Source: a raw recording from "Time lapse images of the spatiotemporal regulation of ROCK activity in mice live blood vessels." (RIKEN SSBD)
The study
Subcutaneous arterioles of living mice were imaged by two-photon microscopy before and after focal laser ablation. Mice carried a FRET biosensor for ROCK, ERK or PKA, or a calcium sensor in smooth muscle; some received fasudil, hexamethonium, atropine or PBS.

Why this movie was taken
It is one of several ROCK-sensor recordings under atropine (muscarinic receptor blocker; dose unknown, presumably given beforehand), alongside control and hexamethonium recordings. Top: total sensor fluorescence (structure, not activity). Bottom: FRET/CFP ratio relative to baseline, blue 0.8, green 1.05, red 1.3 (higher = more ROCK activity), grey where saturated. One optical plane, 145 x 36 µm, 0.284 µm/pixel; 40 frames, 5.01 s apart, 0 to 195 s. Frames 1-10 are baseline; 11-15 are black, with ablation inferred in that pause; imaging resumes at frame 16 (74 s). Saved target, presumably the ablation site: 49% across, 30% down. The sensor is not specific to smooth muscle, ratios are uncalibrated and unreliable in burned tissue and flowing blood, channel identities are inferred, and motion and focus are uncorrected.

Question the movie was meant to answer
Under atropine, do the vessel's shape and ROCK sensor ratio change after focal laser ablation, and if so where and when?

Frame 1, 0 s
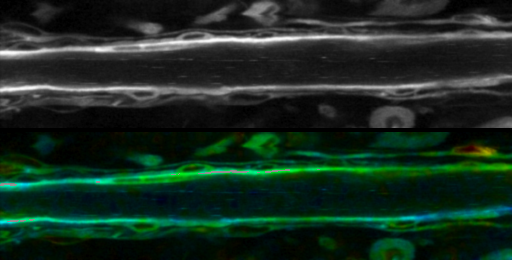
The system is a small arteriole in the skin of a living mouse. Endothelium lines its lumen, smooth muscle wraps around that, and connective-tissue cells lie outside. In smooth muscle, calcium activates myosin light-chain kinase, while RhoA-driven ROCK inhibits myosin phosphatase, so myosin stays phosphorylated and tone is held for a given calcium level (PMC12650322). The experiment will burn one point, presumably on the wall nearer the elongated interstitial cells, about midway along the segment. It asks whether narrowing and ROCK activation follow when muscarinic receptors are blocked. Those receptors can relax vessels through endothelial nitric oxide or contract muscle directly, so atropine tests whether acetylcholine contributes.

At baseline the vessel is open: two smooth, nearly parallel walls enclose a lumen roughly 9-13 µm wide, with no focal constriction. Thin streaks along its axis are probably blood cells or platelets carried by flow. Dark-centred ovals against the wall are probably mural or adventitial cells whose nuclei exclude the sensor; this sensor alone cannot separate endothelium from muscle.

The ROCK ratio sits mostly near or slightly below the middle of its range. At one end the two walls match, both near 0.97; toward the other end the target wall reads a little higher, about 1.03, than the wall facing it. One perivascular cell near that other end reads high, from activity or motion. Saturated stretches near the target cannot be read.

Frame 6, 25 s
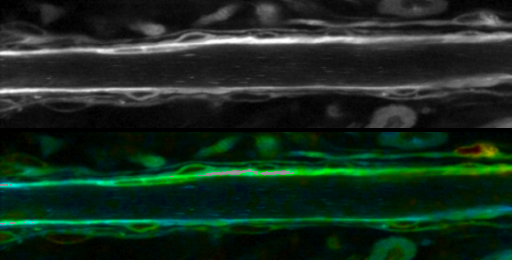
The arteriole holds steady tone through this part of the baseline: its walls stay nearly parallel, the lumen keeps its width, and changing streaks along the axis indicate that flow probably continues. With muscarinic receptors presumably already blocked, smooth-muscle contraction and intraluminal pressure remain balanced. Without a pre-drug recording, though, we cannot say whether atropine shifted that balance.

ROCK activity shows no sustained trend. The wall near the target thickens and brightens at 5 s, thins again, then broadens at 25 s, enlarging the unreadable saturated stretch without narrowing the vessel. Pulse, breathing or focus shifts probably bring a different slice of wall into the plane. The rounded interstitial cell nearby changes outline and dims, perhaps for the same reason, although an immune cell reshaping itself is possible.

The high-ratio perivascular cell stays high throughout, making brief motion a less likely cause; sustained ROCK activity or autofluorescence fits better.

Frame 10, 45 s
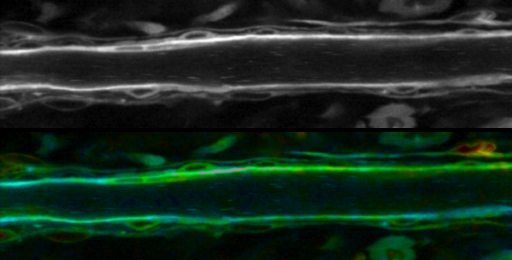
The arteriole reaches the last frame before the ablation pause with its tone still in balance. The lumen stays about 9-13 µm across along its length and neither wall develops a local constriction, so smooth-muscle force and blood pressure probably still offset each other. Streaks keep changing along the axis, consistent with continuing flow.

The ROCK ratio shows no lasting rise. The wall opposite the target, toward one end, reads only about 1% higher at 35-40 s and then falls back, while the saturated stretch near the target narrows as that wall thins. A response after ablation must exceed these fluctuations.

The rounded interstitial cell near the target fades from view by 45 s. Meanwhile, a small cell across the vessel changes outline and the whole vessel shifts slightly. Such scattered changes favour tissue movement through the optical plane, weakening the idea of an immune cell reshaping itself. The high-ratio perivascular cell also changes outline but stays high, so its signal is not specific to the coming injury.

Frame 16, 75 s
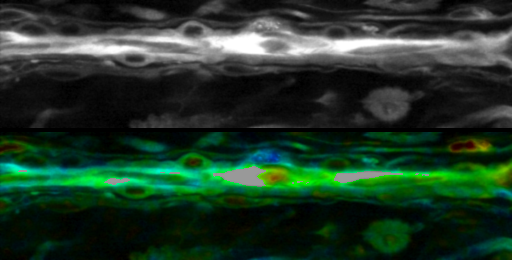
The arteriole has constricted strongly across the unseen ablation pause. The opposite wall has moved in against the target wall, and only a thin slit, 2-3 µm wide, remains between them on one side of the burn; no flow streaks are seen. The walls' combined width falls from roughly 15 to 9 µm. A row of small rounded profiles now studs the outer wall, absent at baseline: these are probably ring-like smooth muscle cells cut across, swelling outward as they shorten around the vessel. Dark-centred mural cells also look rounder. Focus has probably shifted too, since a grazing section could also hide the lumen, but the rounded muscle profiles and the inward movement of the outer layers favour real narrowing.

Injury probably released calcium-driven contraction, with ROCK helping to sustain it. The ratio has risen only modestly, by 2-8%, mainly along the opposite side; the target wall beside the burn does not rise and reads slightly below its baseline. Packed cells also brighten and saturate the centre, hiding the ratio there.

The granular, low-ratio patch just outside the target wall is probably burned tissue, so neither it nor the high-ratio oval beside it is reliable evidence of ROCK activity. If the block is effective, muscarinic signalling is not required for this constriction.

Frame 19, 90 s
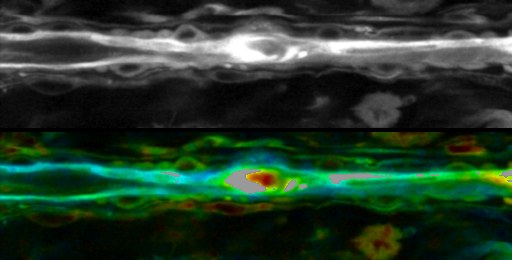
The arteriole is partly reopening at one end, while its injured middle stays closed. From 85 s the opposite wall there moves outward and the residual slit widens into a dark lumen, about 7 µm wide by 90 s. Local muscle relaxation, or pressure refilling a slack segment, would explain this. Returning focus probably helps, since the walls also look thinner, but adjacent outer cells move outward too.

The ROCK ratio falls along most of the wall as the lumen opens. The opposite wall at the open end peaks at about 1.03-1.06 around 85 s, partly saturated, and is back near 0.98 by 90 s, so the early rise was not sustained and may partly have reflected a grazing section. The target wall on either side of the burn now reads below its own baseline. Closure at the middle therefore persists without a readable, widespread wall ROCK rise.

At the injury, small bright bodies appear by 80 s and persist beside the saturated core, perhaps cell fragments or a platelet plug; its high ratio is unreliable. Meanwhile, outer cells opposite the burn and a distant interstitial cell rise in ratio by 10-15% from 80 s. Injury signals might reach them, but dim signal and focus shifts could contribute.

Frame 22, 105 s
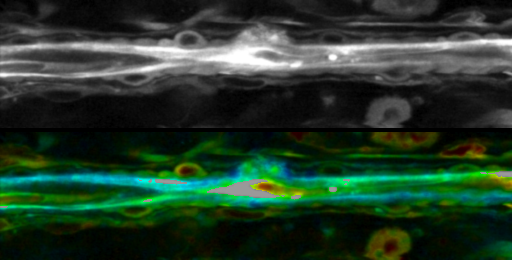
The arteriole keeps reopening toward its injury, but the middle stays closed. At the reopened end the walls stay about 8 µm apart, and the lumen's tapered tip advances roughly 10 µm toward the burn, as if pressure is prising apart a still-contracted segment. The clear channel, however, is only about 4-6 µm wide, because inner wall material now bulges in from the opposite side. A blunt-ended dark strip with a bright rim lies in that bulge, probably the elongated nucleus of an endothelial cell pushed inward by the contracted wall, or a fold. Beyond the burn, a small bright body creeps several micrometres away from it along the vessel, faster after 95 s. It may be a fragment or platelet clump in a very narrow channel, far slower than normal arteriolar flow.

The granular patch outside the target wall enlarges and becomes lumpy, perhaps from blebbing or leaked material, although focus may contribute.

The ROCK ratio shows no wall-wide rise; the target wall at the open end instead sinks to about 0.92, against 0.97 at baseline, while the facing wall reads about 0.99. One mural cell beside the closed stretch rounds up and its rim reads higher, compatible with local contraction, but its dim nuclear signal is unreliable. The high signal in outer cells opposite the burn weakens by 105 s, arguing against a sustained response there.

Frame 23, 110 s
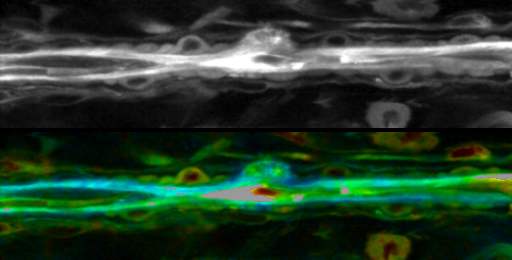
The arteriole's reopening pauses over these 5 s, while its middle stays closed. At the open end the lumen narrows slightly, from about 8 to 6-7 µm between the walls, and its tapered tip retreats about 2 µm from the burn. Renewed muscle tone or a dip in pressure could do this, but the vessel also shifts sideways and mural nuclei beyond the burn come into view, so a changed optical plane is at least as likely.

Beyond the burn, the bright body moves another 3 µm or so away, now squared off and joined by other elongated pieces. They are probably cells or fragments squeezed along a nearly collapsed channel, which would mean the closure is not completely sealed there. The granular patch rounds up with a clearer edge, consistent with a swelling or blebbing cell.

The ROCK ratio in readable wall shows no coordinated rise. The rounded mural cell's rim stays mildly high, but saturation still hides the closed core.

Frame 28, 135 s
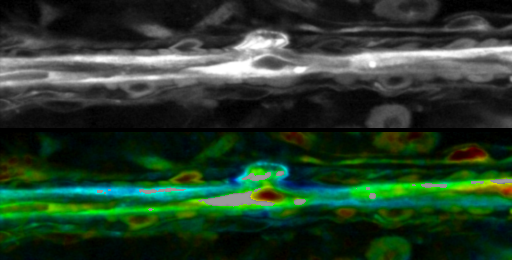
The arteriole is narrowing slightly at its open end, or appearing to. The walls there draw in from about 7 to 6 µm apart, and the clear channel from about 5 to 4 µm at its widest, yet its slit now reaches closer to the burn. The target wall thickens inward while the vessel's outer width barely changes, so a grazing section is at least as likely as renewed muscle shortening. The blunt-ended strip along the opposite wall keeps its place and shape, as expected of a wall cell or fold.

The ROCK ratio climbs modestly from about 115 s along the opposite wall at the open end, from about 1.00 to 1.04, against 0.97 at baseline, while the target wall there stays depressed near 0.92. Beyond the burn, the target wall only recovers to its baseline of about 1.03. This one-sided rise could reflect recovering ROCK-supported tone, but it accompanies the change in wall section.

Outside the target wall, the granular patch condenses into a brighter, sharply rimmed body, probably a dying cell or coagulated debris; its rising ratio is unreliable. The bright body beyond the burn stalls until 120 s, then moves about 6-9 µm by 135 s, if it is the same one, supporting a leaky closure. One distant interstitial cell's ratio falls from about 1.18 to 1.06, so its earlier rise was not sustained.

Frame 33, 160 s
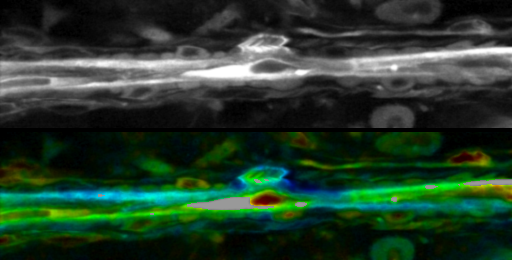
The arteriole stops narrowing, yet its injured middle stays closed. At the open end the clear slit reaches its thinnest, about 2.6 µm, at 150 s, then widens again to about 3-4 µm, and 4-5 µm near the burn, by 160 s. Fine oblique streaks appear in it from 150 s and fill it by 155-160 s. These are probably blood cells, or folds of endothelium in a partly slack wall. Beyond the burn, darker gaps begin to separate the walls by 160 s, hinting at early reopening there. So small and reversible a narrowing weakens the idea of renewed contraction, although focus still drifts.

The bright body beyond the burn moves about 5 µm farther, mostly between 140 and 145 s, then stalls. Such stop-start transport fits pulses of pressure through a leaky closure. The saturated core's tapered tip extends about 4 µm into the open end, perhaps from packed cells or platelets.

The modest ROCK ratio rise persists along the opposite wall from the open end to just short of the burn, at about 1.05-1.07, without spreading beyond it, while the target wall at the open end stays low, near 0.91. The burned body abruptly looks hollow and angular at 160 s; collapse or a changed section could explain it.

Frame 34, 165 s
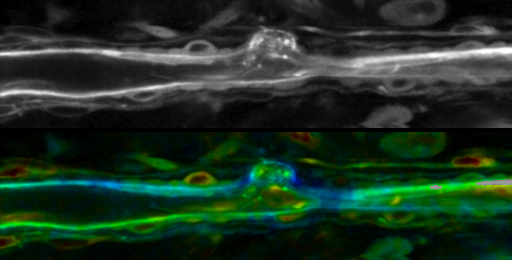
The arteriole now appears widely open up to its injury. Within 5 s the clear lumen at the open end goes from 3-4 to about 11 µm, slightly wider than its baseline of 9-10 µm, and tapers into a pocket beneath the burn; just beyond, the walls still converge. Pressure refilling a relaxed segment fits, since both walls move outward by about 3 µm and the muscle profiles at the far open end flatten into a smooth wall, while those nearer the burn stay rounded. But both walls also become thin and crisp, so a return to the vessel's midplane probably exaggerates the speed.

The saturated core disappears, leaving a dim pocket with scattered granules leading into the burned body, now rounded and speckled. A loose plug may have dispersed, or moved out of plane. The target wall ends abruptly at the edge of the pocket, so it is probably breached there, but no leak is visible.

The opposite wall keeps its modestly raised ROCK ratio, about 1.04, and the target wall stays low, about 0.92. The rise therefore survives the clearer section, yet does not prevent opening.

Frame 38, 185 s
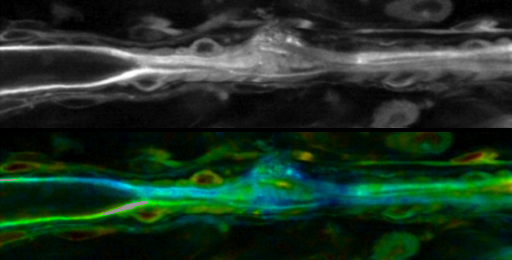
The arteriole stays open until 180 s, then closes, or appears to, within 5 s. Changing streaks in the lumen up to 180 s suggest blood cells still move there, and beyond the burn a second lumen about 4-6 µm wide opens at 175-180 s, with bright cells or fragments inside at 175 s. The vessel thus reopens on both sides of a persistent neck. Meanwhile lumpy, folded material refills the pocket beneath the burn, probably cell debris or platelets; the clearing at 165 s therefore did not last.

At 185 s the clear lumen ends in a sharp taper about 30 µm short of the burn, and the lumen beyond the burn also disappears. At the taper the opposite wall moves inward about 4-5 µm, more than its outer layer, and its mural cell bulges outward, consistent with renewed local contraction. But the burned body, distant cells and wall brightness change simultaneously, so a grazing section probably contributes. The uninjured end stays about 10 µm wide, arguing against vessel-wide constriction.

The opposite wall keeps its modestly raised ROCK ratio, slightly higher near the future taper at 180 s, but saturation hides that spot at 185 s. The target wall stays low, so closure does not match a uniform ROCK rise.

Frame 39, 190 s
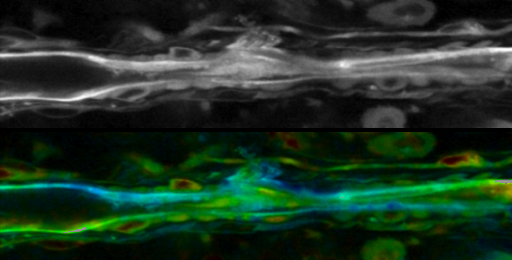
The arteriole remains narrowed around its injury, but the near-complete closure at the taper loosens slightly. The walls there separate from about 2 to 3-4 µm, and the adjacent mural cell flattens from a rounded bulge to an oblique oval, as expected if contracted muscle eases. A new optical plane is an equally good explanation, since the whole tissue slides about 5 µm along the vessel and the burned body now looks fan-shaped. The uninjured end stays open at about 10-11 µm, at or slightly above its baseline width.

The partly opened gap contains dim, ragged projections along the target wall rather than a clear lumen. These are probably folded endothelium, adherent platelets or packed cells, and they could keep resistance high even if muscle relaxes.

Saturation has mostly left the opposite wall beside the taper. Its ROCK ratio reads modestly high, much like its neighbours, so no strong local peak accompanies the narrowing, while the facing target wall stays low. The core's higher ratio is unreliable amid debris.

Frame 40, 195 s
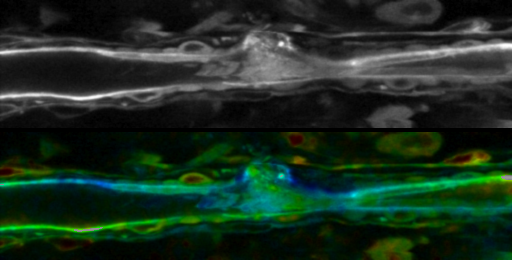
The arteriole is open again up to its injury, as at 165-180 s, while the segment at and just beyond the burn stays closed. Within 5 s the gap at the former taper widens from about 3-4 to 8 µm, and the opposite wall's mural cell flattens. Muscle relaxation and refilling could do this, but the target wall mostly thins on its inner side, so the near-closure at 185 s was probably largely a grazing section. The open end is now about 12 µm wide, roughly a quarter wider than at baseline, as if blood pressure distends a relaxed segment behind the obstruction, if that side is upstream. Muscle profiles still bulge along the walls beside the burn, so contraction probably persists there. Beyond the neck, a slit about 4-5 µm wide reappears.

A lobed, granular mass now fills the lumen beneath the burn and appears continuous with the burned body through the disrupted target wall. It is probably a platelet-rich plug with cell debris, so obstruction may add to muscle narrowing.

The opposite wall at the open end keeps its modestly raised ROCK ratio, about 1.06; the target wall stays low, about 0.90. With atropine presumably effective, local closure lasts to the end without a strong, vessel-wide ROCK rise, although the ratio inside the plug is unreliable.

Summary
Arteriolar smooth muscle sets lumen width against blood pressure: calcium drives myosin phosphorylation, and ROCK sustains it by inhibiting myosin phosphatase. From 0 to 45 s, with muscarinic receptors presumably blocked, the vessel held steady tone with an open lumen of about 9-13 µm. During the unseen ablation pause it constricted strongly, so by 75 s at most a 2-3 µm slit remained in this plane and rounded muscle profiles studded the wall. One end reopened from 85 s to about 7 µm at 90 s, thinned to under 3 µm of clear channel by 150 s, and was about 11 µm wide by 165 s. A second, narrower lumen opened beyond the burn at 175-180 s. An apparent re-closure at 185 s reversed by 195 s and was probably largely a grazing section. By then the open end was about 12 µm wide, a quarter above its baseline, as if distended behind an obstruction.

The segment around the burn never fully recovered. By 195 s a granular mass, probably platelets and cell debris, filled the lumen there. The ROCK ratio rose modestly, mainly on the opposite side, at 75-85 s and fell by 90 s. From about 115 s it rose along the opposite wall on the open side, from 0.97 at baseline to about 1.06, while the facing target wall sank from 0.97 to about 0.91.

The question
Partly answered. Shape clearly changes under atropine: the vessel is open at 0-45 s, nearly closed along the visible segment at 75 s, and locally obstructed to 195 s while both flanks reopen, one widely. If the block was effective, muscarinic signalling is not required for constriction. The ROCK ratio changes weakly and unevenly: a brief modest rise at 75-85 s, a fall by 90 s, then a one-sided rise persisting at 165-195 s. No strong, sustained, vessel-wide rise appears, and none beyond the burn. Two control recordings also constrict around the burn; one develops a strong late ROCK rise beyond it, to about 1.15-1.2, and the other does not, so these few recordings cannot show whether atropine altered the response. Saturation hides the core, focus drifts, and onset falls in the pause, so ROCK's causal role stays open.

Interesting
1. The two walls diverge in ROCK ratio at the reopened end, although they matched at baseline. The injured side may lose RhoA-ROCK signalling while the opposite side recovers tone. Another atropine recording, with its target on the other side, ends with the same target-low pattern (about 0.95 against 1.06); one control shows no divergence at that end and the other no rise opposite. Confidence is moderate for the pattern, low for the cause. Test with volumetric imaging, a smooth-muscle-restricted sensor and a ROCK-insensitive control sensor.

2. A granular mass joins the burned body to the lumen at 195 s. It may be a haemostatic plug, so obstruction could outlast muscle contraction. Confidence is moderate for a mass, low for its composition. Test with platelet and fibrin labels, plasma dye and platelet depletion.

3. The mural cell on the target wall beside the burn rounds up after ablation and its oval stays high in ratio, although nearby wall reads low. It could be locally activated or injured, but dim nuclear signal could mislead. Confidence is low. Test with cell-type labels, simultaneous calcium imaging and fasudil.

